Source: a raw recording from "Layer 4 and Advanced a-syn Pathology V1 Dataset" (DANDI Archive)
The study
Alpha-synuclein preformed fibrils (PFFs), which seed Lewy-like aggregates, were injected into mouse primary visual cortex (V1), and neuronal calcium was imaged there in living mice: layer 4 at 3-6 months, and an advanced stage at 11-13 months.

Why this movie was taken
It is one of many recordings following V1 activity, not picked for its content. It is a visual stimulation run (DG, read as drifting gratings; stimulus times not stored) in a live Thy1-jRGECO1a mouse 13 months after injection; fibrils or control is not stated. Two-photon imaging of jRGECO1a, a red calcium indicator in excitatory neurons, brighter when they fire; it does not label aggregates. Left: fluorescence, fixed contrast. Right: same field, dF/F against each pixel's 30th percentile in the clip, 0% black to +24% white; fine speckle is noise, embossed edges are tissue motion. The clip is 59.6 s, 150 frames, from raw frames 766-1365 of 1500 (10 per s), 4 averaged per frame, so fast events are blurred. Frames were rigidly aligned (up to 3 px) and smoothed in time and space; bleaching was not corrected. Scale not recorded; view may be rotated or mirrored.

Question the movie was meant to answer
What activity, if any, do V1 excitatory neurons show during visual stimulation at this late stage, and where and when?

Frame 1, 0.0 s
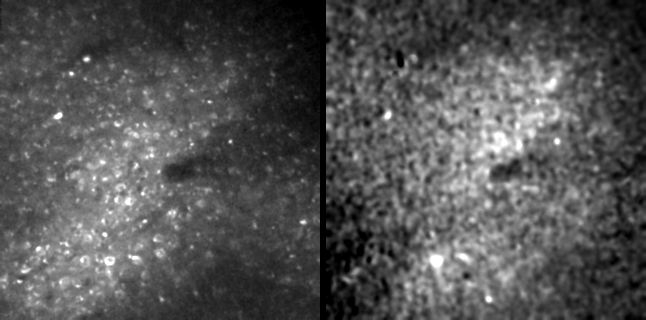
Excitatory neurons of V1 carry the signal here. When they spike, voltage-gated channels let calcium in, and jRGECO1a brightens within a fraction of a second, then fades more slowly. Many somata appear as rings because the indicator stays largely in the cytoplasm and out of the nucleus. The haze between them is neuropil, the mixed dendrites and axons of many cells, and the dark elongated gap near the centre is probably a blood vessel, which lacks indicator and absorbs light. In healthy V1, gratings drive sparse subsets of neurons tuned to orientation and direction. This run asks what of that activity can be seen 13 months after injection, when seeded alpha-synuclein could have disturbed synapses or killed cells.

At the start, the population is mostly quiet, with a few cells probably active: one ring-shaped soma far from the vessel stands out in dF/F, with a smaller neighbour beside it. Neuropil alongside the vessel is also diffusely raised, suggesting shared input or local dendritic and axonal calcium, though uncorrected bleaching or a small focus shift could contribute. Very bright compact spots may be indicator-filled, unhealthy cells or lysosomal deposits, so brightness alone does not mean firing. Without stimulus times, none of this can yet be called visually evoked.

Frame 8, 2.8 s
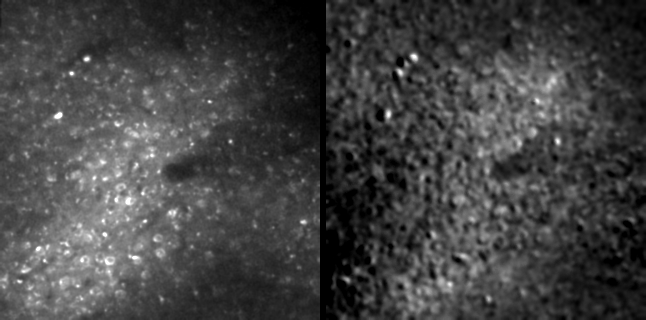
A burst of shared activity in V1 builds, holds for about a second and then dies away. Neuropil calcium rises across much of the field by 0.4 s, stays on a plateau to 1.6 s, and falls by 2.8 s to a level about 6% dimmer. A patch beside the vessel outshines its surroundings only at 0.4-0.8 s. At 2.8 s most tissue is lower but still above baseline, while the corner of the densely labelled band is at or below it. Many dendrites and axons were probably active together, from gratings, a change in arousal or movement, or spontaneous cortical activity. Tissue shift grows late, as bright-dark edges on compact spots show, and may deepen the fall.

The strongly active soma peaks at 0.4 s, about 17% above its surroundings, stays high at 0.8 s and has lost its dF/F signal by 1.2 s, leaving a dimmer ring. That fits a brief spike burst followed by calcium clearance and indicator decay, and argues against a static deposit. Its smaller neighbour now shows edge-like contrast, so its earlier activity is less certain. A couple of other spots brighten briefly on the far side of the field, one at 0.8 s and one at 1.6 s, suggesting sparse, non-synchronous firing.

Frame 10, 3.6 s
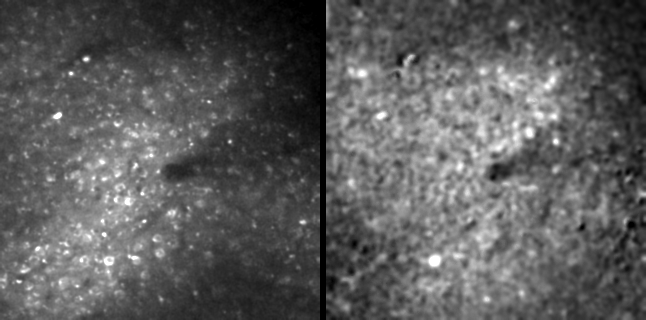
A second wave of shared activity sweeps V1, joined by the same neuron that fired at the start. Neuropil calcium recovers modestly by 3.2 s, then rises sharply by 3.6 s across the territory between the vessel and the sparsely labelled side, where it had been lowest. The early recovery may partly reflect tissue settling, since bright-dark edges weaken, but the later jump, with the vessel gap still dark, fits near-synchronous calcium entry into many dendrites and axons. Shared visual drive or an arousal change could cause this.

The ring-shaped soma within the densely labelled band that was active at 0.0-0.8 s switches on again between 3.2 and 3.6 s, to about 10% above its surroundings, and its ring brightens in raw fluorescence too, so it probably fired a second burst. Two bursts about three seconds apart suggest a repeatedly driven cell. Smaller spots brighten elsewhere, including a pair far from the vessel and one beside it; these could be somata or dendrites. The long-bright compact body also rises, but it showed motion edges earlier, so I would not call that firing.

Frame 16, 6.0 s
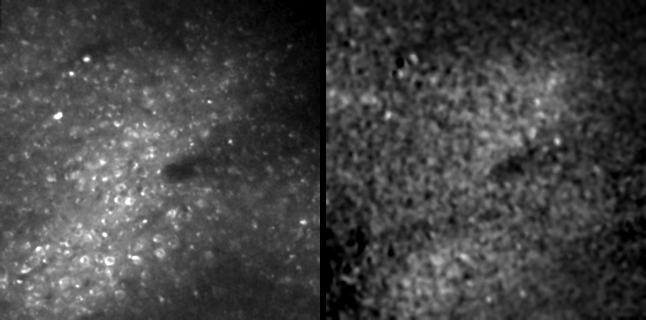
The second wave of shared V1 activity crests and then collapses. Neuropil calcium is highest at about 4.0 s, drops sharply by 4.4-4.8 s, holds at a modest level to 5.6 s, then sinks again by 6.0 s. Dendrites and axons probably lost their common drive, letting pumps and buffers clear calcium. The second dip could mark another small fluctuation in input or slight tissue movement. Weak elevation persists beside the vessel and in part of the densely labelled band.

The ring-shaped soma that switched on by 3.6 s is still bright at 4.0 s but has lost its signal by 4.4 s, consistent with a brief burst. A smaller spot across the band is bright at 4.0 and 4.4 s, about 12% above its surroundings, and almost gone by 4.8 s, so a second cell or process probably fired slightly later within the wave. The long-bright compact body turns into a bright-dark edge, supporting movement rather than firing there. Visual drive remains unproven.

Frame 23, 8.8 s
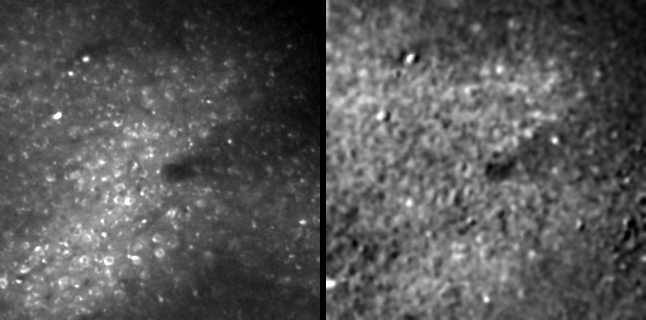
V1 enters a third, more sustained rise in shared activity, probably alongside movement by the animal. Neuropil calcium stays low through 6.4 s, climbs by 6.8-7.2 s across the sparsely labelled side and the tissue next to the vessel, and remains raised at 8.8 s, whereas the second wave collapsed within about a second. Many dendrites and axons may be receiving prolonged input. In healthy mice, running and arousal can raise V1 activity, but bright-dark edges, strongest around 8.0 s, mean that tissue displacement or a focus change could explain part of this rise.

Individual firing is harder to identify. A small spot in the densely labelled band peaks at 6.8 s and fades by 8.0 s, suggesting a brief calcium transient in a soma or process. The spot across the band that was active at 4.0-4.4 s brightens again at 8.8 s; its return at the same place as the neuropil is raised makes a second burst in one cell or process plausible. The long-bright bodies brighten with dark flanks, which fits displacement better than spiking.

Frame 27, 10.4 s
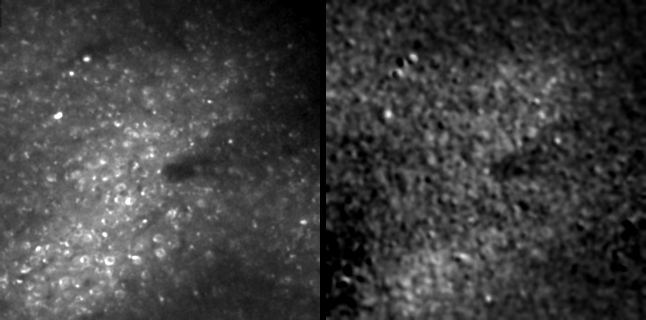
The third wave of shared V1 activity crests and then subsides, probably as the common input to many dendrites and axons weakens and calcium is cleared. Neuropil calcium peaks around 9.2 s, is still high at 9.6 s, and falls steeply through 10.0 to 10.4 s. The wave has lasted over two seconds, longer than the second. The decline is uneven: calcium drops furthest along the field's edge away from the vessel, while weak elevation persists in part of the densely labelled band and just beyond the vessel. Dark mottling in one corner of that band suggests tissue shift exaggerates the fall there.

The band spot that returned at 8.8 s peaks at 9.2 s, about 13% above its surroundings, persists at 9.6 s and is gone by 10.0 s. It has now risen and fallen with two successive waves, so it is probably a soma or process that fires when the shared input arrives. Another spot near the vessel appears at 9.6 s, dims at 10.0 s and is lost by 10.4 s, possibly a later-firing cell. The long-bright compact body stays raised as neuropil falls, which fits continued displacement or a focus change.

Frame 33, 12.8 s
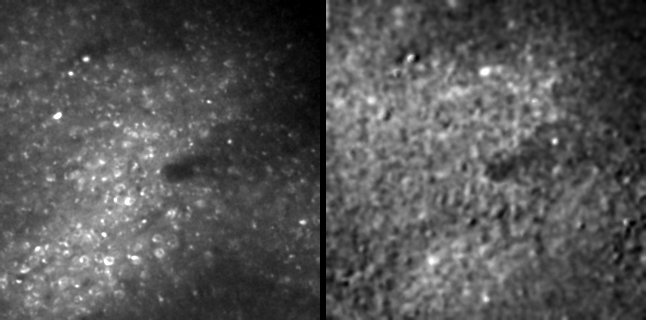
V1 reaches a trough and then builds a fourth, slower rise in shared activity, probably as input to many dendrites and axons increases again. Neuropil calcium is low at 10.8 s and begins recovering by 11.2 s. It climbs stepwise to 12.8 s, mainly from the vessel toward the long-bright compact bodies, unlike the second wave's abrupt jump. Bright-dark edges at 11.6-12.4 s suggest that tissue shift, perhaps from animal movement, contributes. Neuropil stays raised as many of these edges soften at 12.8 s, favouring some real calcium entry.

Two neighbouring spots beyond the densely labelled band brighten at 11.2-11.6 s; one then fades while the other strengthens through 12.8 s. This divergence suggests sustained firing in one soma or process, since displacement should affect both similarly. The ring-shaped soma that fired at 0.4 and 3.6 s brightens again at 12.4-12.8 s, but only about 7% above its surroundings, so it may have fired more weakly. The largest long-bright body gains a dark flank and then loses its brightness, again fitting displacement.

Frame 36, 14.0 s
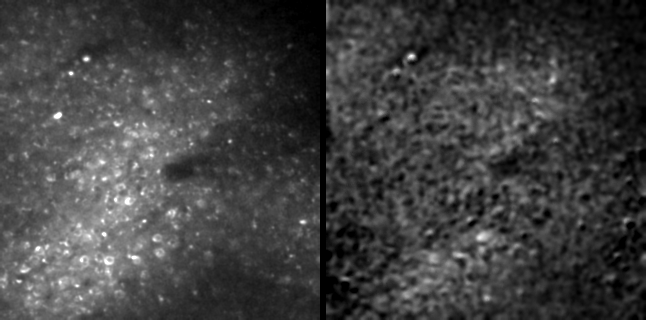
The fourth wave of shared V1 activity ends, probably because common input to many dendrites and axons wanes and calcium is cleared. Neuropil calcium is still high at 13.2 s, falls by 13.6 s and is low across most of the field at 14.0 s, so this slow-building wave collapses faster than it rose. Weak elevation persists beyond the vessel and in part of the densely labelled band, as after the third wave. Renewed bright-dark edges and dark mottling in the band's corner mean tissue shift probably deepens the fall.

Individual cells change at different times. The strengthening spot beyond the band dims by 13.2 s and is gone by 13.6 s, and the band responder is lost by 13.2 s, consistent with brief firing. A compact spot near the vessel fades later, by 14.0 s. Meanwhile, a ring-shaped soma at the band's edge rises from 13.6 to 14.0 s against the falling neuropil, so it may have just fired, though nearby motion edges make this tentative.

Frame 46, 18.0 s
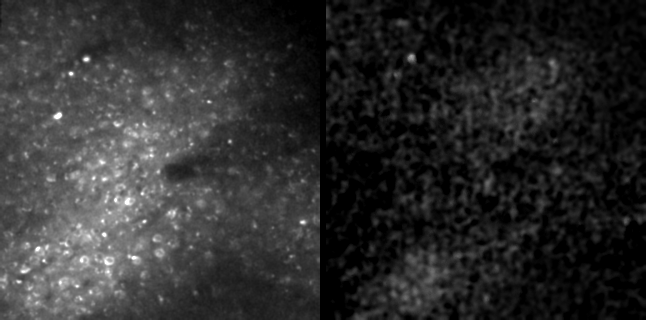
V1 falls into a trough and then mounts a fifth wave of shared activity, one that owes less to movement than the last two. Neuropil calcium bottoms out at 14.8 s, is recovering by 15.2 s, is high across most of the field by 16.0 s, and stays raised through 17.2 s before collapsing by 18.0 s to below the earlier trough. Bright-dark edges are sparse and the vessel gap stays dark, so broad calcium entry into dendrites and axons is the likelier cause. The last few rises are about four seconds apart, which could reflect repeated gratings or a spontaneous rhythm.

Individual responders emerge late in the wave. A spot far from the vessel, beyond the compact bodies, appears by 16.4 s and is strongest at 17.2 s, about 16% above its surroundings; another at the band's margin is bright at 16.8-17.2 s, and a third joins within the band at 17.2 s. All are gone by 18.0 s, fitting brief firing in somata or processes. The tentative ring-shaped soma from 14.0 s fades by 14.8-15.2 s, as motion edges also vanish, so its firing remains unproven.

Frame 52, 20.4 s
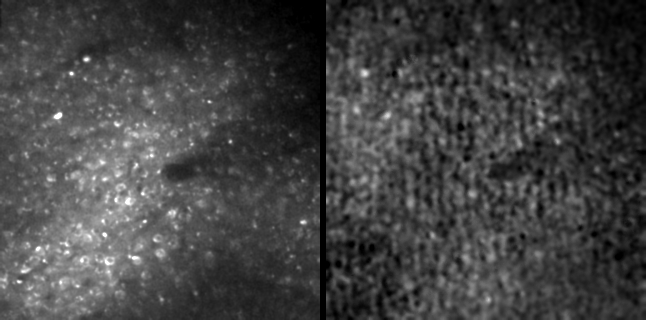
V1 reaches another trough at 18.4 s and then builds a sixth shared rise, probably as common input again drives calcium into many dendrites and axons. Neuropil calcium recovers at 18.8 s, is clearly raised by 19.2 s, pauses, and is climbing again at 20.4 s, when it is strongest on the sparsely labelled side around the compact bodies but low in the band's corner. Troughs at 10.8, 14.8 and 18.4 s strengthen the case for a roughly four-second rhythm, whether from gratings or internal fluctuation. Movement contributes: bright-dark edges appear from 19.2 s, and fine regular striping at 20.4 s suggests a small image shift.

The ring-shaped soma that fired at 0.4 and 3.6 s is active again: faint at 19.2 s, about 12% above its surroundings at 19.6 s, dim at 20.0 s and gone by 20.4 s. This is a further brief spike burst early in a shared rise, so the cell fires with some waves and skips others. Two spots near the compact bodies emerge by 20.4 s, so their firing is tentative. The largest compact body brightens off-centre with a dark flank, again fitting displacement.

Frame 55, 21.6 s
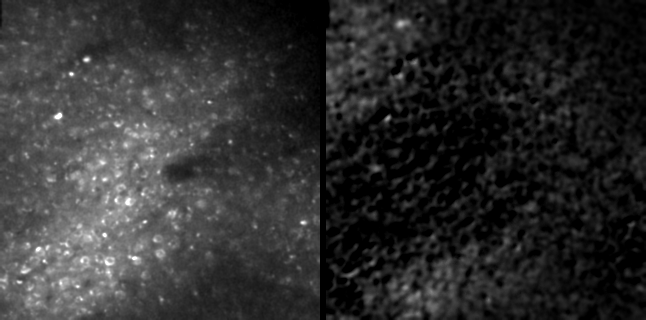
The sixth wave of shared V1 activity crests and ends, probably as common input to many dendrites and axons fades and calcium is cleared. Neuropil calcium peaks at 20.8 s, slips by 21.2 s and collapses by 21.6 s across much of the densely labelled band and toward the vessel. Weak elevation survives beyond the compact bodies and at one end of the band. Bright-dark edges grow from 21.2 s, so displacement or a focus change probably deepens this fall.

Individual signals follow different courses. The spot across the band that was active at 4.4 and 9.2 s is faint at 20.4 s, peaks at 20.8 s, about 10% above its surroundings, dims at 21.2 s and is gone by 21.6 s. Its peak coincides with the neuropil crest, as at 9.2 s, which fits one soma or process firing repeatedly with shared input. The two tentative spots near the compact bodies fade by 21.2 s, making brief firing plausible. One at the band's margin and another beyond the compact bodies outlast the neuropil fall, so they may be later responders.

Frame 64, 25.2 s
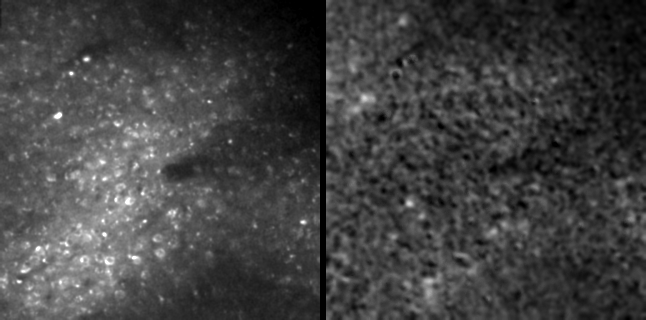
V1 reaches a deep trough at 22.0-22.4 s, then mounts a seventh shared rise, probably as common input again drives calcium into many dendrites and axons. Raw fluorescence is the lowest so far, but the field has been slowly dimming, and with that allowed for the trough is about as deep as the one at 18.4 s. Neuropil calcium recovers at 22.8 s, is high across most of the field by 23.2-23.6 s, sags by 24.4 s and climbs again to 25.2 s, so this wave has two phases. The trough comes about four seconds after the last, which supports the four-second rhythm. Motion edges are now few and mostly confined to the compact bodies, favouring real calcium entry, although a focus change could still deepen the trough.

Individual responders join the second phase. A patch beside the largest compact body emerges by 24.8 s and strengthens by 25.2 s. The spot across the densely labelled band that fired at 4.4, 9.2 and 20.8 s also returns, about 10% above its surroundings, fitting repeated firing in one soma or process. The two late responders from 21.6 s are lost by 22.4 s; signals near both places return by 25.2 s, possibly the same cells firing again.

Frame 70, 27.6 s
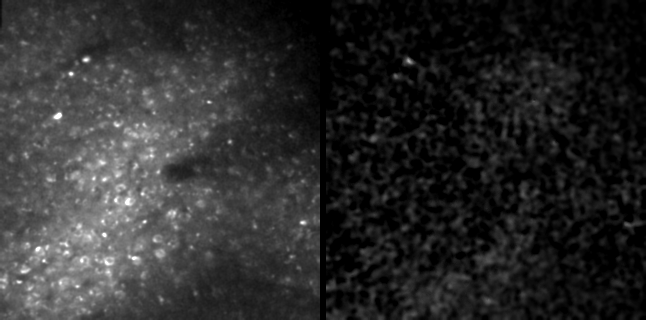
V1's seventh shared wave ends, and a brief rebound follows, probably because common input to dendrites and axons returns only weakly. Neuropil calcium falls from 25.2 s to a shallow trough at 26.0-26.4 s, about four seconds after the last deep one. It recovers modestly at 26.8 s, mainly around the compact bodies and at one end of the band, then drops again by 27.6 s, leaving about half the field near its reference level. Small dips at 24.4, 26.0 and 27.6 s are under two seconds apart, so faster fluctuation now overlies the four-second rhythm; if gratings drive it, their onset and offset could each contribute. Fine striping at 26.8-27.2 s and a compact body that turns dark suggest that displacement or a focus change deepens the last dip.

The band spot from 25.2 s peaks at 25.6 s, dims at 26.0 s and is gone by 26.4 s, fitting a brief burst. Another spot, across the field from the compact bodies, persists from 25.6 to 26.4 s as neuropil falls, so a separate soma or process probably fired. The patch beside the largest compact body is already nearly lost by 25.6 s. Brightening of the other compact bodies at 27.2-27.6 s looks like displacement.

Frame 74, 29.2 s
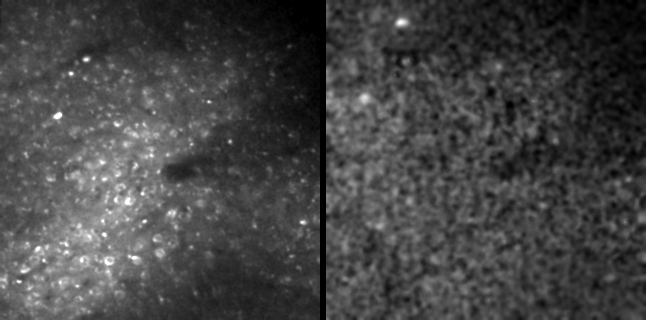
V1 bottoms out and then mounts a strong new shared rise, probably as common input again drives calcium into many dendrites and axons. Neuropil calcium stays low at 27.6-28.0 s, starts recovering by 28.4 s, and climbs through 28.8 to 29.2 s, a gain of nearly 6%. The rise is broad: it is strong around the compact bodies and along the nearby part of the densely labelled band, and the tissue beyond the vessel gains as much in proportion, although the dim far corner shows it poorly. This dip follows the last by only about 2 s, but it was shallow, and the new crest comes four seconds after the one at 25.2 s, so the slower rhythm is irregular rather than lost. The compact bodies lose their brightness as neuropil rises, which supports displacement or a focus change at 27.6 s; dark flanks beside them at 28.8-29.2 s show that some shift persists.

Two localised responders join the rise. A spot beyond the compact bodies is faint at 28.8 s and very bright at 29.2 s, nearly 20% above its surroundings, and the patch beside the largest compact body that lit at 25.2 s stands out again at 29.2 s. Neither has a dark partner, so firing in two somata or processes is likely, though their decay has yet to be seen.

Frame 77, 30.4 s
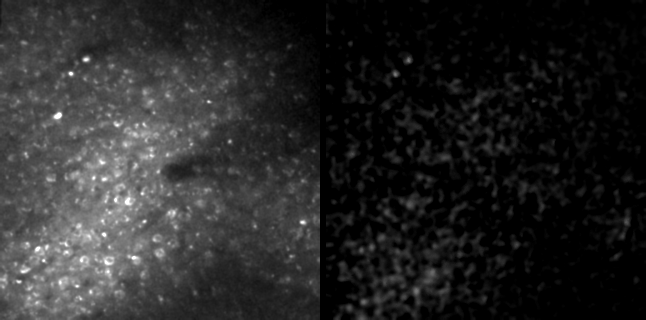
V1's latest shared wave holds briefly and then collapses, probably as common input to many dendrites and axons stops and calcium is cleared. Neuropil calcium is still high at 29.6 s, having spread more evenly toward the vessel, but falls by 30.0 s and is near or below baseline almost everywhere by 30.4 s. Only the densely labelled band's far end stays weakly raised, as in several earlier troughs. Motion edges remain few, so lateral shift explains little of the fall, though a focus change could add to it.

The two localised responders now show their decay. The spots beyond the compact bodies and beside the largest one both dim by 29.6 s and are lost by 30.0 s, ahead of the steepest neuropil fall. That strengthens the case for brief spike bursts in two somata or processes. Two compact bodies stand out faintly at 30.4 s as the surrounding tissue darkens, which fits slight displacement better than firing.

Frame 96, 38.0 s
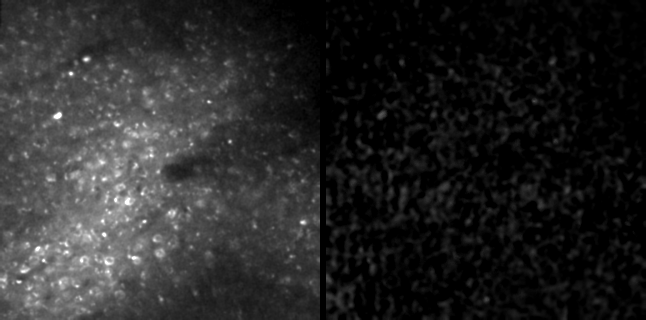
V1 falls to a deep trough at 30.8 s, then a cluster of neurons fires as shared activity returns, probably with common input to many dendrites and axons. By 31.6 s, with neuropil calcium only beginning to recover, the ring-shaped soma in the densely labelled band that fired at 0.4, 3.6 and 19.6 s shines again, about 20% above its surroundings, and its ring brightens in raw fluorescence. At 32.0 s two neighbours are nearly as strong, another cell across the field is clearly active, and two weaker spots in the band join. All but the weaker spots are lost by 32.8 s, without dark partners, so near-synchronous spike bursts are likely.

Neuropil calcium stays moderately raised from 32.0 to 34.0 s, most on the sparsely labelled side, though embossed texture means displacement contributes. It reaches a trough at 34.8 s, rises again by 36.0 s with fewer motion edges, and then settles by 36.8-38.0 s to a middling level with little fluctuation. Deep troughs at 30.8 and 34.8 s keep the four-second spacing.

A spot beyond the compact bodies brightens at 35.6-36.0 s and is gone by 36.8 s, fitting brief firing. A spot at the band's far edge, faint at 31.6 s and brighter at 35.6 s, lies at the field's border, where a small image shift could mimic activity.

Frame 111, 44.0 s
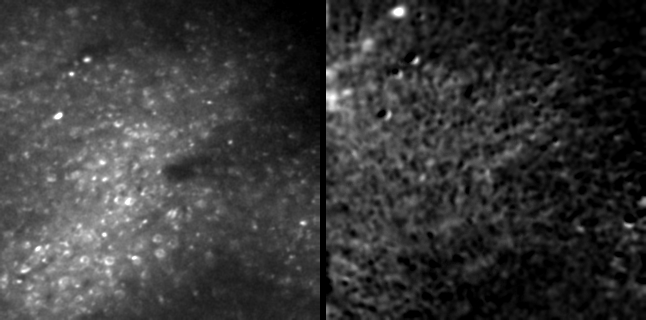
V1 goes through a quiet stretch and then re-activates strongly from one side, probably as common input returns to many dendrites and axons. Neuropil calcium changes little from 38.0 to 39.6 s, rises slightly at 40.0-40.8 s and more clearly at 41.2 s, with image displacement at the field's edge, then sinks at 42.0 s. That trough is dark mainly because the field has slowly dimmed; with the dimming allowed for it is shallower than those at 18.4, 22.0 and 30.8 s. By 43.2 s calcium has jumped by about 9% around and beyond the compact bodies, and by 44.0 s the rise covers most of the field, the largest shared wave so far against the slow decline. The four-second rhythm is hard to see during the quiet stretch, but bleaching alone cannot explain a signal that recovers. Strong bright-dark edges on the compact bodies suggest animal movement, so arousal may drive the rise while displacement or a focus change exaggerates it.

Individual responders differ in timing. A spot beyond the compact bodies is brightest at 43.2 s and dimmer at 44.0 s, while another, farther out, appears by 43.6 s and is over 40% above its surroundings at 44.0 s. Neither has a dark partner, so firing in two somata or processes is likely. Bright spots at the field's very edge are less secure because the tissue shifted.

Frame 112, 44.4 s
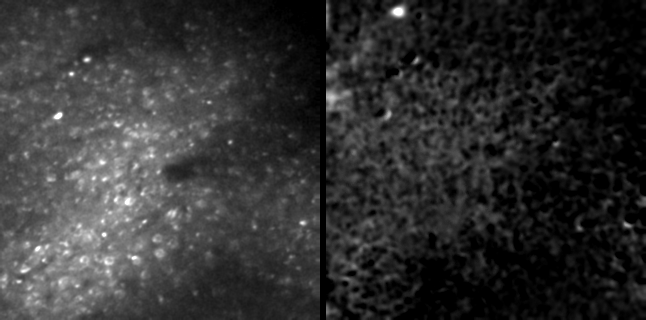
V1's latest shared wave begins to subside within about 0.4 s of covering most of the field, probably as common input to dendrites and axons weakens and calcium clearance overtakes entry. Neuropil calcium falls throughout, by 1-2.5%, most beyond the compact bodies, where it had risen highest. Tissue beyond the vessel and along the densely labelled band's far side had risen least and so reaches baseline first, while calcium stays moderately raised from the compact bodies to the vessel. The compact bodies keep much the same bright-dark edges, so the tissue is still displaced from its usual position. Because that lateral offset changes little while neuropil dims, real calcium decay is a likely contributor, though a focus change could still add to it.

Individual signals separate further. The spot beyond the compact bodies that was already dimming is now almost lost, completing a brief transient, while the farther one remains very bright, consistent with later or longer firing. A diffuse patch at the field's edge weakens but persists, and displacement keeps its origin uncertain.

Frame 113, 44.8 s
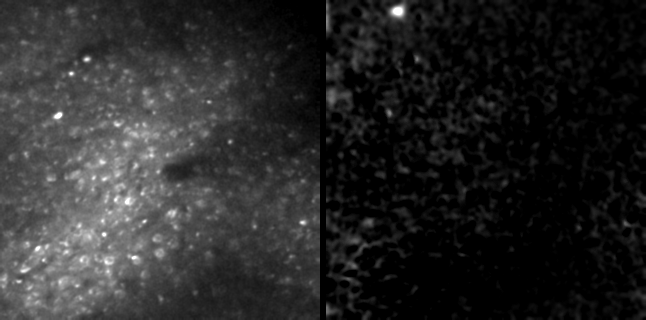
V1's latest shared wave now collapses, probably because common input to dendrites and axons has stopped and calcium clearance dominates. Neuropil calcium, still moderately raised between the compact bodies and the vessel at 44.4 s, falls close to baseline across most of the field by 44.8 s, leaving only faint patches near the compact bodies and at the densely labelled band's near end. The compact bodies lose most of their bright-dark edges over the same 0.4 s, so the tissue is settling back. Part of this steep drop could therefore be a position or focus change reversing, unlike the earlier fall, when the offset was steady.

The neuron or process far beyond the compact bodies stays very bright as both neuropil and displacement fade, which strengthens the case for prolonged or repeated firing there. Its raw fluorescence holds between 44.4 and 44.8 s, nearly 50% above its surroundings, so decay has not begun. The diffuse patch at the field's edge weakens as the tissue settles, so displacement probably contributed to it.

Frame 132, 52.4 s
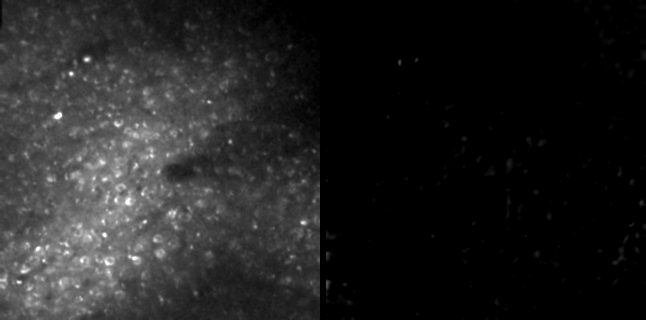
V1's shared activity continues through a stretch that looks dark mainly because the field has slowly dimmed by well over a tenth since the start. The wave that crested at 44.0 s is over by 45.6 s. Neuropil calcium then ripples weakly near 46.4 s, rises at 48.4 s, falls to a trough at 49.6-50.0 s, rises again at 50.8 s and sinks by 52.4 s. The larger rises are each about 4% from trough to crest and reach most regions of the field, only modestly smaller than many earlier waves, so common input to dendrites and axons is probably still arriving. The dimming itself fits bleaching or a slow focus change. A renewed image offset from 50.0 s adds uncertainty to the last rise and fall.

The neuron or process far beyond the compact bodies is nearly lost by 46.0 s and gone by 47.2 s, completing a transient that supports real firing. A nearby spot, at the place that fired at 17.2 s, brightens at 49.2-50.0 s while neuropil is falling and is gone by 50.8 s, so one cell may have fired again out of step. The recurrent ring-shaped soma in the densely labelled band fires once more, rising from 50.0 s, about 11% above its surroundings at 50.8 s and gone by 52.0 s. The largest compact body brightens by 50.8 s, but its history of displacement argues against calling that spiking.

